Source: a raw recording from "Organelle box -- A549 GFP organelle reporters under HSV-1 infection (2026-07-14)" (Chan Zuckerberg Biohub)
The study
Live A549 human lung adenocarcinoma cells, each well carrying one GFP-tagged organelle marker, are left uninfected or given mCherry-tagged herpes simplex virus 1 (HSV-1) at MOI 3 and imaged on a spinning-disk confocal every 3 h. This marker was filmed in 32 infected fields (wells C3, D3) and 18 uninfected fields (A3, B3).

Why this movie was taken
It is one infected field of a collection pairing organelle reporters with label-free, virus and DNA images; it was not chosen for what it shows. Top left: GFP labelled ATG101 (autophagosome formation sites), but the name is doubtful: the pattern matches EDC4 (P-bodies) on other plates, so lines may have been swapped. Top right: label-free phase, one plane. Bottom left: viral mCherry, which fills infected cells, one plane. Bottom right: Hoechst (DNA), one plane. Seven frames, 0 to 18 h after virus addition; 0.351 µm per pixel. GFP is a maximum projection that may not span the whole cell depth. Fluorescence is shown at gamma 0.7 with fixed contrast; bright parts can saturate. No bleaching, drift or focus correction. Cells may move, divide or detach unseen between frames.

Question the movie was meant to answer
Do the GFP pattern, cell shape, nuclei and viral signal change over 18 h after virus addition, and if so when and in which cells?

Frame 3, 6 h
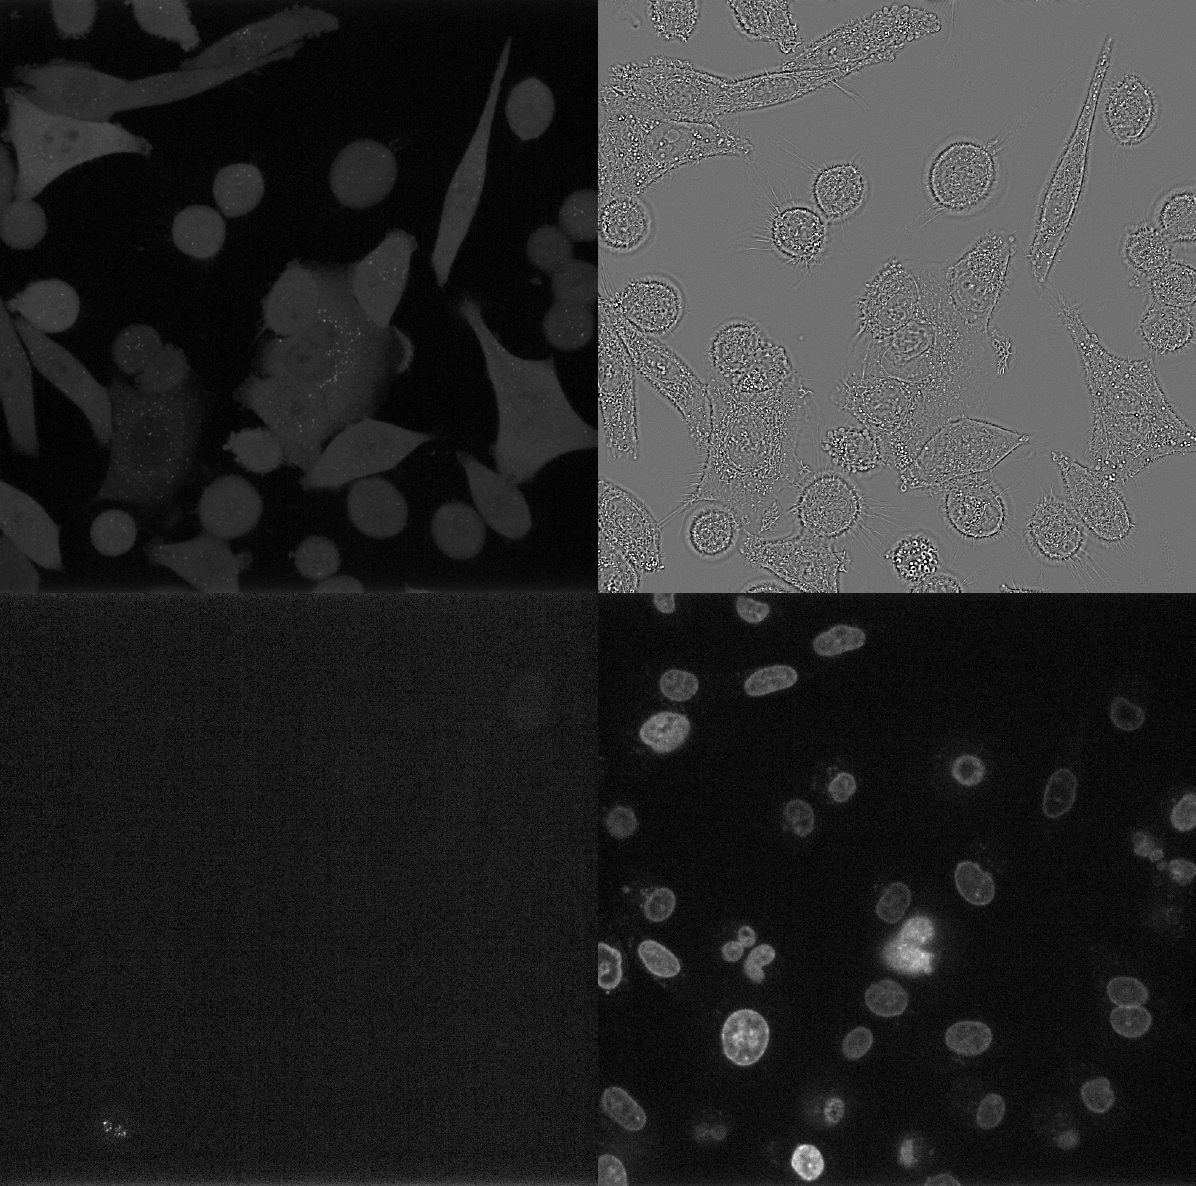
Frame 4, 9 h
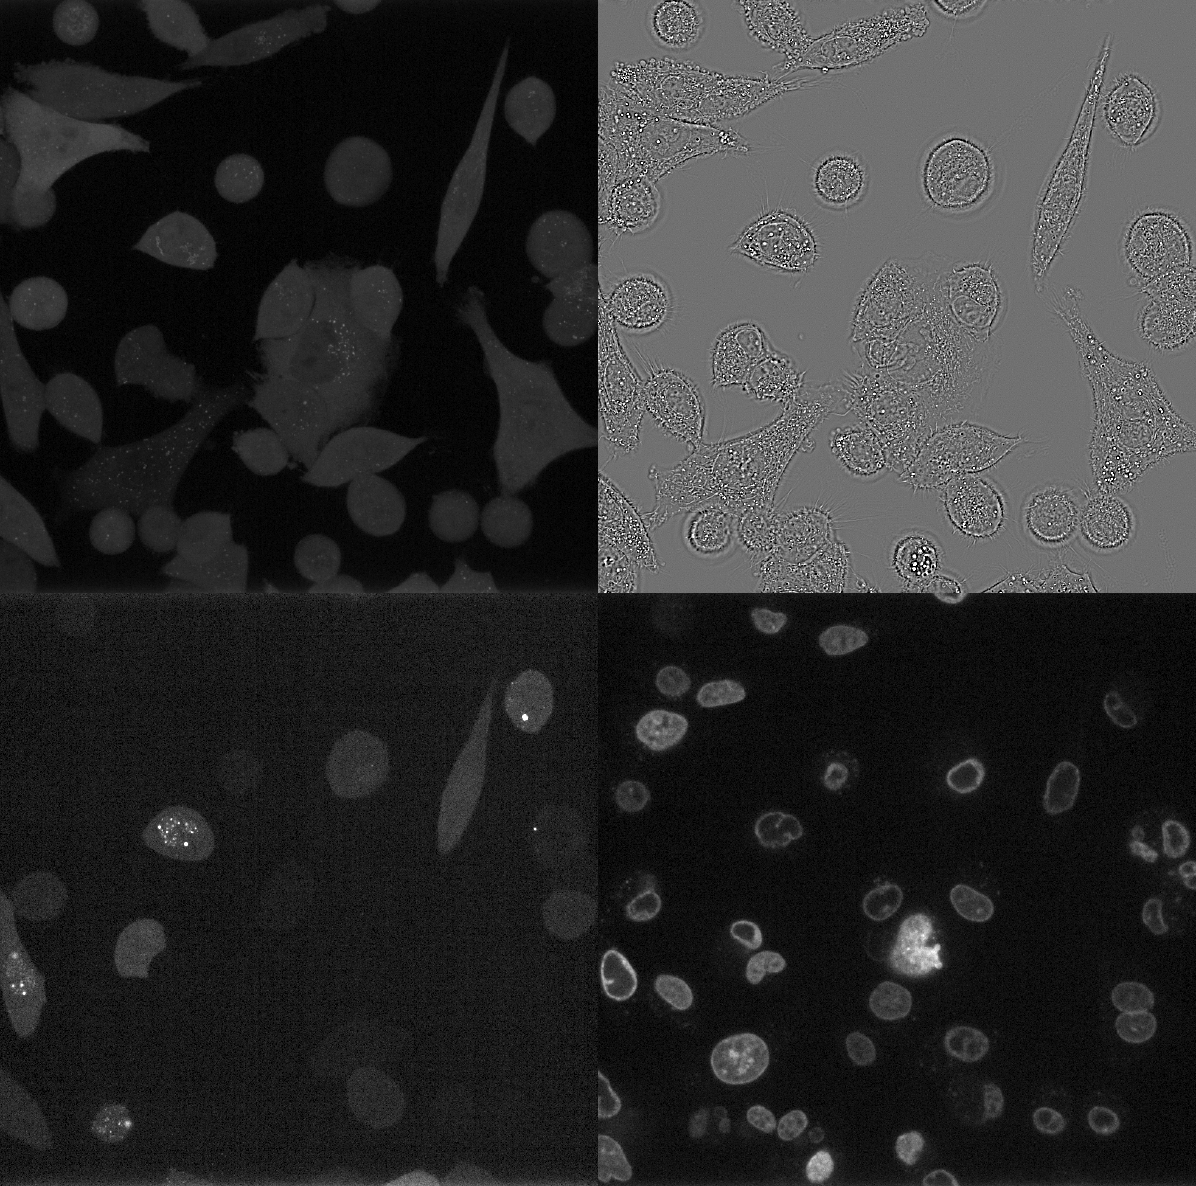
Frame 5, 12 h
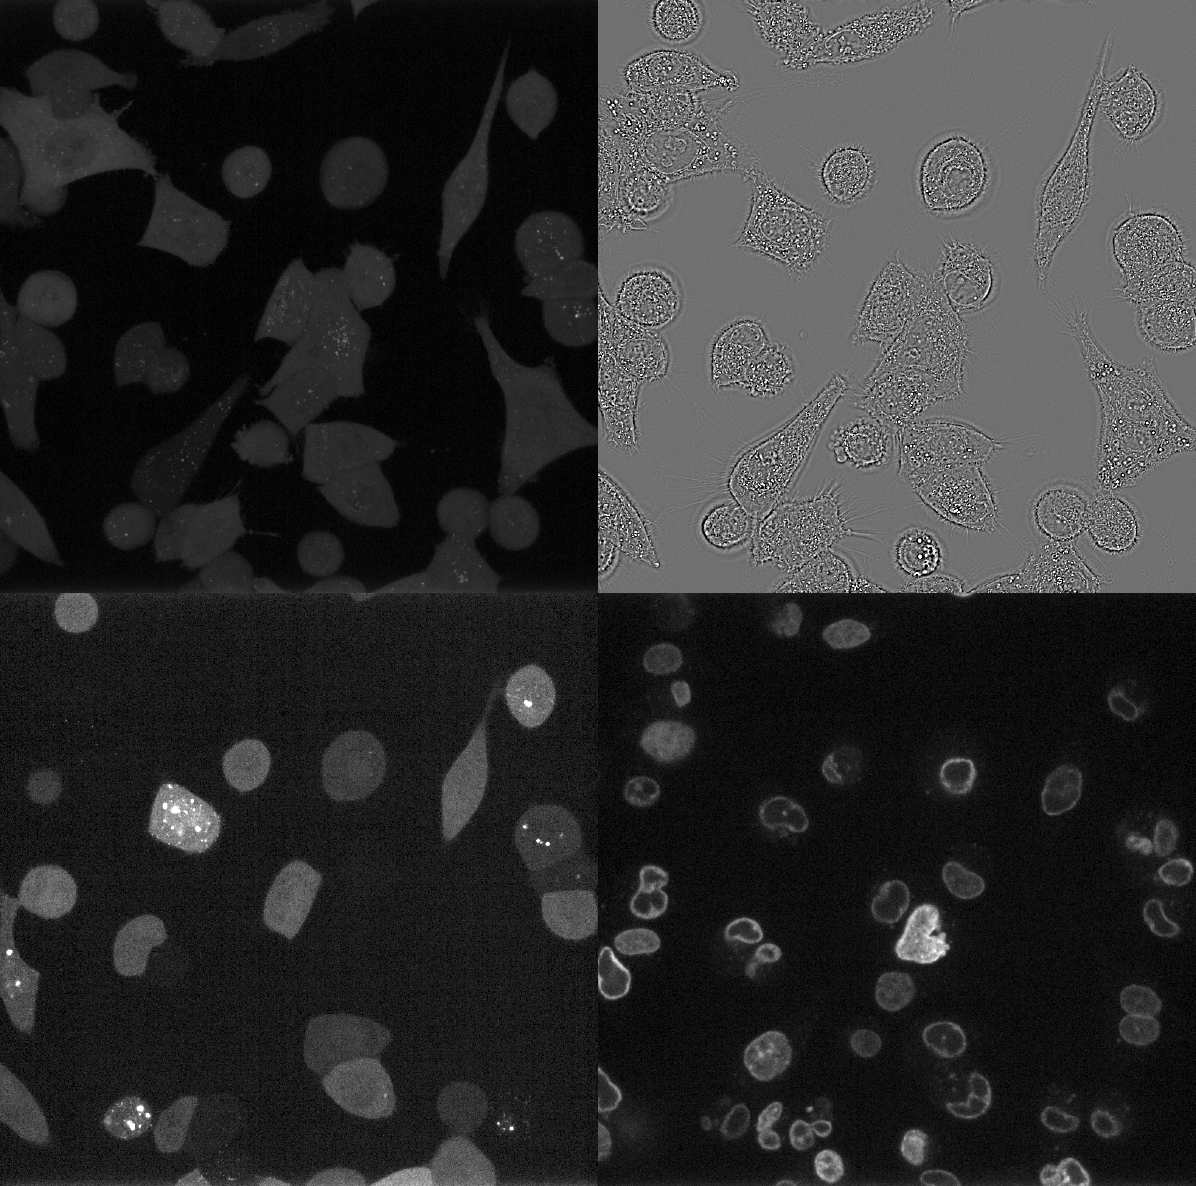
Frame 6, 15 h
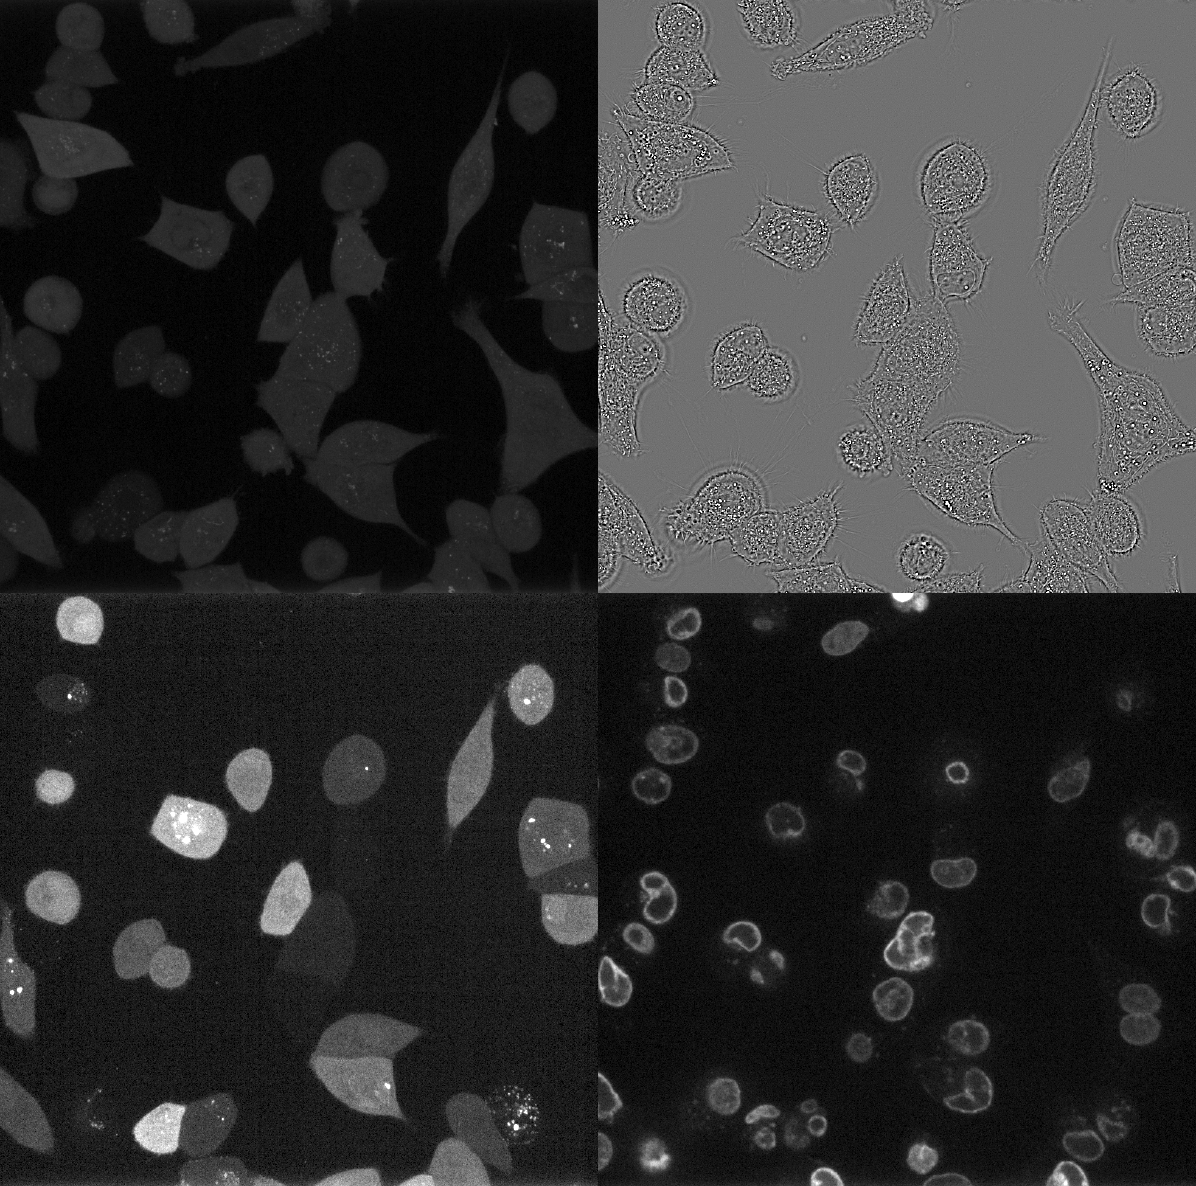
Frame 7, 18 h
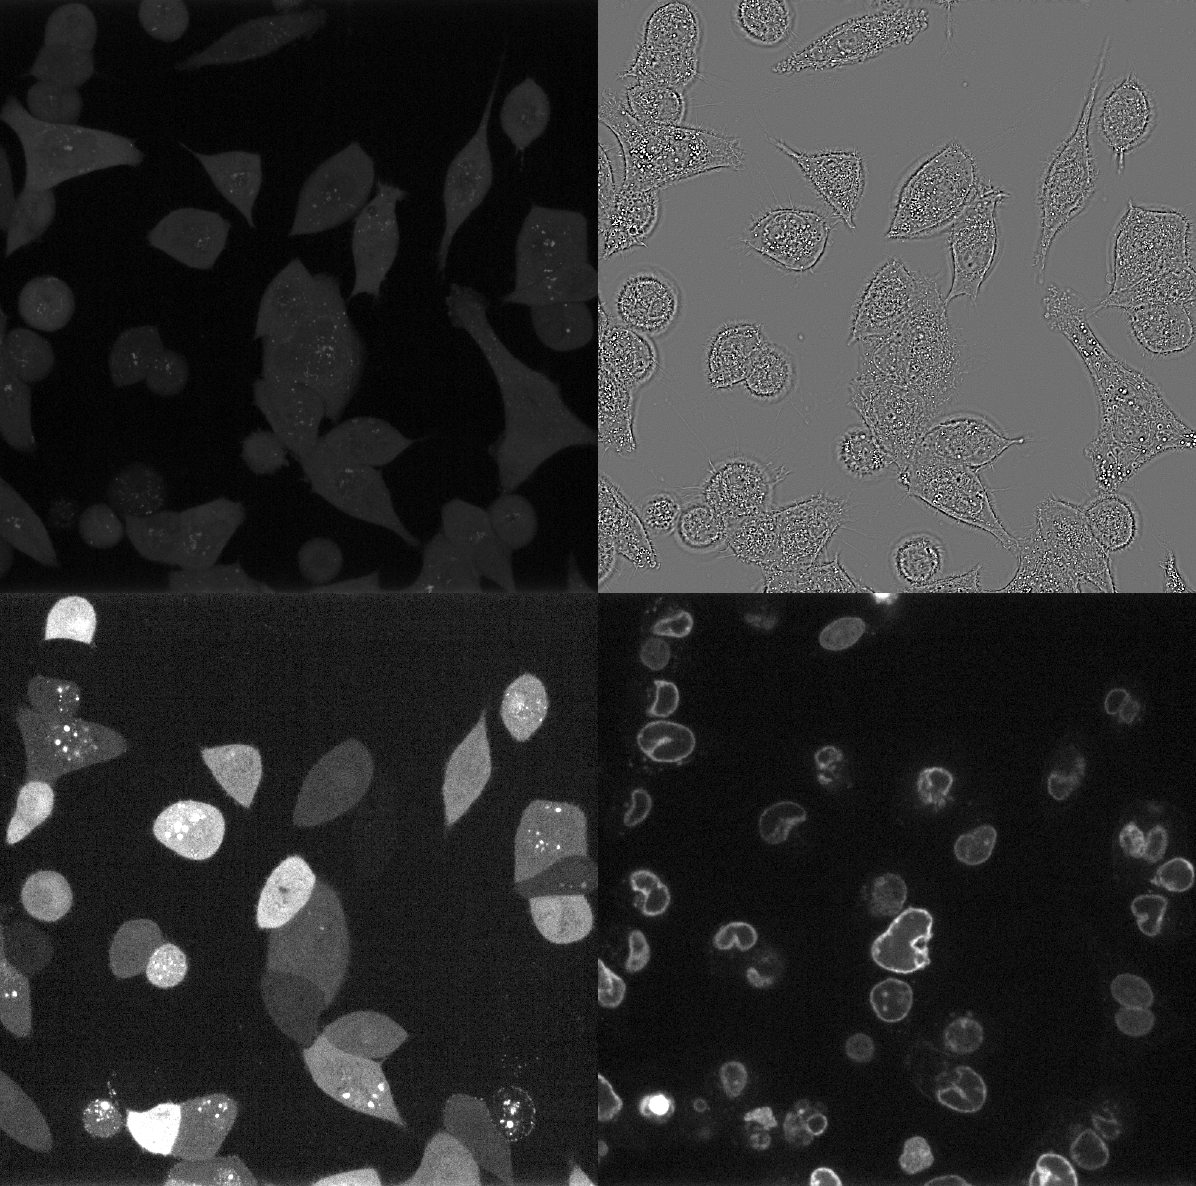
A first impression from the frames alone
Two early mCherry-positive cells seem to stall while later starters overtake them. Seen: the large round cell is among the clear positives at 9 h and already has a rimmed nucleus, yet by eye its mCherry changes little or even falls through 18 h. The spindle, the angular cell and the central cell's upper neighbour brighten strongly over the same period. The larger member of the left-hand pair also stays moderate from 9 to 18 h, while its small partner goes from near background at 12 h to brighter than it. Inference: infection may start and remodel chromatin but be held at low expression by attenuated or defective genomes, host restriction or early shutoff. Onset time would then not predict final output. Respreading, by thinning a cell in a single-plane image, could explain part of the low signal in the large round cell.

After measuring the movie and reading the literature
A few early virus-glowing cells stop getting brighter
In one field, two clearly placed cells (of 16 tracked) that were among the first to make the herpesvirus's red reporter levelled off at low brightness after 12 to 15 h while later starters passed them; why is untested, and published single-cell work already reports that a minority of infected cells change rank.

What cannot be settled comes first: whether total reporter stalls needs a z-stack of mCherry, and why it stalls needs stains for viral genomes and proteins. Neither exists. The comparison that could be run, with other fields at matched starting brightness, did not support a special class.

What is seen is narrower. HSV-1-infected cells light up at different times. Among 16 tracked cells, two well-placed early ones levelled off at low brightness while later starters passed them. The large round cell goes 16, 28, 30, 27 from 9 to 18 h; the larger pair member goes 25, 40, 44, 44 while its partner climbs from 0.4 to 166. Both rise about 1.6-1.8-fold before stopping, so the stall starts at 12 to 15 h, not 9 h. Neither is clipped or swapped with a neighbour.

Could one optical slice produce this? Partly. The round cell is flat from 12 to 15 h while round and of steady area, and its mCherry edge stays equally sharp, which argues against spreading or defocus then. But from 15 to 18 h it spreads and its integrated signal rises 27%, and its nuclear ring changes apparent size. A crude sphere correction halves part of its deficit, from about threefold to about twofold, at 15 h.

Does onset fail to predict output? In this field it does (rho -0.05, n=16), even without these two cells (0.06, n=14). In three other infected fields early level does predict later level (rho 0.73, n=29), but mostly because very bright starters stay bright; among dim starters the link is weak (rho 0.30, n=15). Early starters ending low are 3 of 6 here (one at the edge) and 0 of 17 elsewhere, but 0 of only 3 once brightness is matched. Slow low cells occur in those fields too. Growth of at most 1.12-fold is seen in 3 of 15 cells here and 0 of 29 elsewhere, followed at once by 1.15, so this looks like the low end of a continuum.

No paper comes with the record. The closest paper opened followed mCherry HSV-1 in Vero cells: early cells usually stay bright, a minority change rank, and loss of focal plane may explain some. A study in lung cancer cells reports wide variation in lag, slope and total.

Low general synthesis is not supported, since GFP does not predict mCherry. Reporter halt should not be read as halted infection: the round cell had a ringed nucleus at 6 h, before clear reporter, and its nucleus kept changing.

Verdict: two true but small examples of known single-cell variability, cause unknown.

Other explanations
1. Single-plane geometry, thinning or focus (about 20% as a major contributor). For: one mCherry slice; A's nuclear ring looks smaller at 15 h; A respreads by 18 h and its integral then rises 27%. Against: A is flat from 12 to 15 h at steady area; edge width is steady; B does not respread. The deciding test, a volume-integrated mCherry, cannot be run here.

2. Dilution in a larger cell (contributes; about 10% as main cause). For: a rough sphere estimate at 15 h (A 3.8; D 6.7, I 7.1, F 7.5, K 7.7) cuts the gap from about threefold to about twofold. Against: A's estimate goes 3.72 to 3.83 while I and K about double. The estimate is uncertain (15 to 18 h it rises to 5.8, but A is then no sphere).

3. Attenuated or few active genomes, host restriction, early shutoff (first reader; about 25%, compatible with the main explanation). For: ringed nucleus with little later reporter. Against: no readout of any of these; the nucleus keeps changing, so halted infection is not shown.

4. Generally poor synthesis. For: A and B have low GFP. Against: final mCherry and GFP do not correlate (rho 0.38, p=0.15 here; -0.37 to -0.03 elsewhere); K has GFP like A and reaches 92.

5. Swapped identities (under 3%).

6. Bleaching or clipping (under 3%): neighbours keep rising; A and B unclipped.

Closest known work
NEAREST: PMC5161387 (passages opened). Vero cells with mCherry HSV-1 at MOI 10 and 100, followed 16-18 h. Cells fluorescent early generally stay high; at MOI 100 under 10% moved between the lowest and highest groups; at MOI 10 the distinction was less prominent. The authors say cytopathic effects and loss of focal plane may explain some switching. Fluorescence correlates with number of replicating genomes. Same: per-cell rank over time with a minority of switchers; its Fig 2 caption suggests such curves are plotted. Left as new here: two A549 examples of an early low plateau at MOI 3.

PMC5676043 (passages opened): HSV-1 CFP in H1299 lung cancer cells; lag, slope and total highly variable; division reduces expression. Differs: 12 h; A and B were not seen to divide.

PMC6570482 (passages opened): fibroblasts; variable onset and rate, about 100-fold ICP4 spread, rare abortive antiviral cells. Differs: early times.

PMC7326776 (passages opened): ICP4-YFP rises to a peak at about 8 h in single cells. Differs: immediate-early protein.

PMC12153267 (passages opened): late-protein threshold for progeny.

PMC10901367 (passages opened): single-neuron kinetics, dual reporter.

PMC8100109 (passages opened): poliovirus slope, maximum and midpoint.

PMC5671993 (opening lines only): HSV-1 onset varies by more than 3 h.

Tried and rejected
Automatic GFP segmentation merged touching cells, so cells were seeded by hand. Region-grown masks leaked for B at 15-18 h and 15 h, F at 9 h, M and Q; those integrals were ignored. Low GFP as predictor of low mCherry: rejected. Separate plateau class: no gap found. My first contrast, 3 of 6 against 0 of 17, does not survive matching for starting brightness and is no longer used as evidence of a special field. Main cell O (26, 57, 11, 119) was lost in tracking, and one D_3_7 cell was ambiguous (endings all at least 102); both left out. Late falls also occur in cells that are not low: F 100 to 87 and C_3_12 g 90 to 83 from 15 to 18 h.

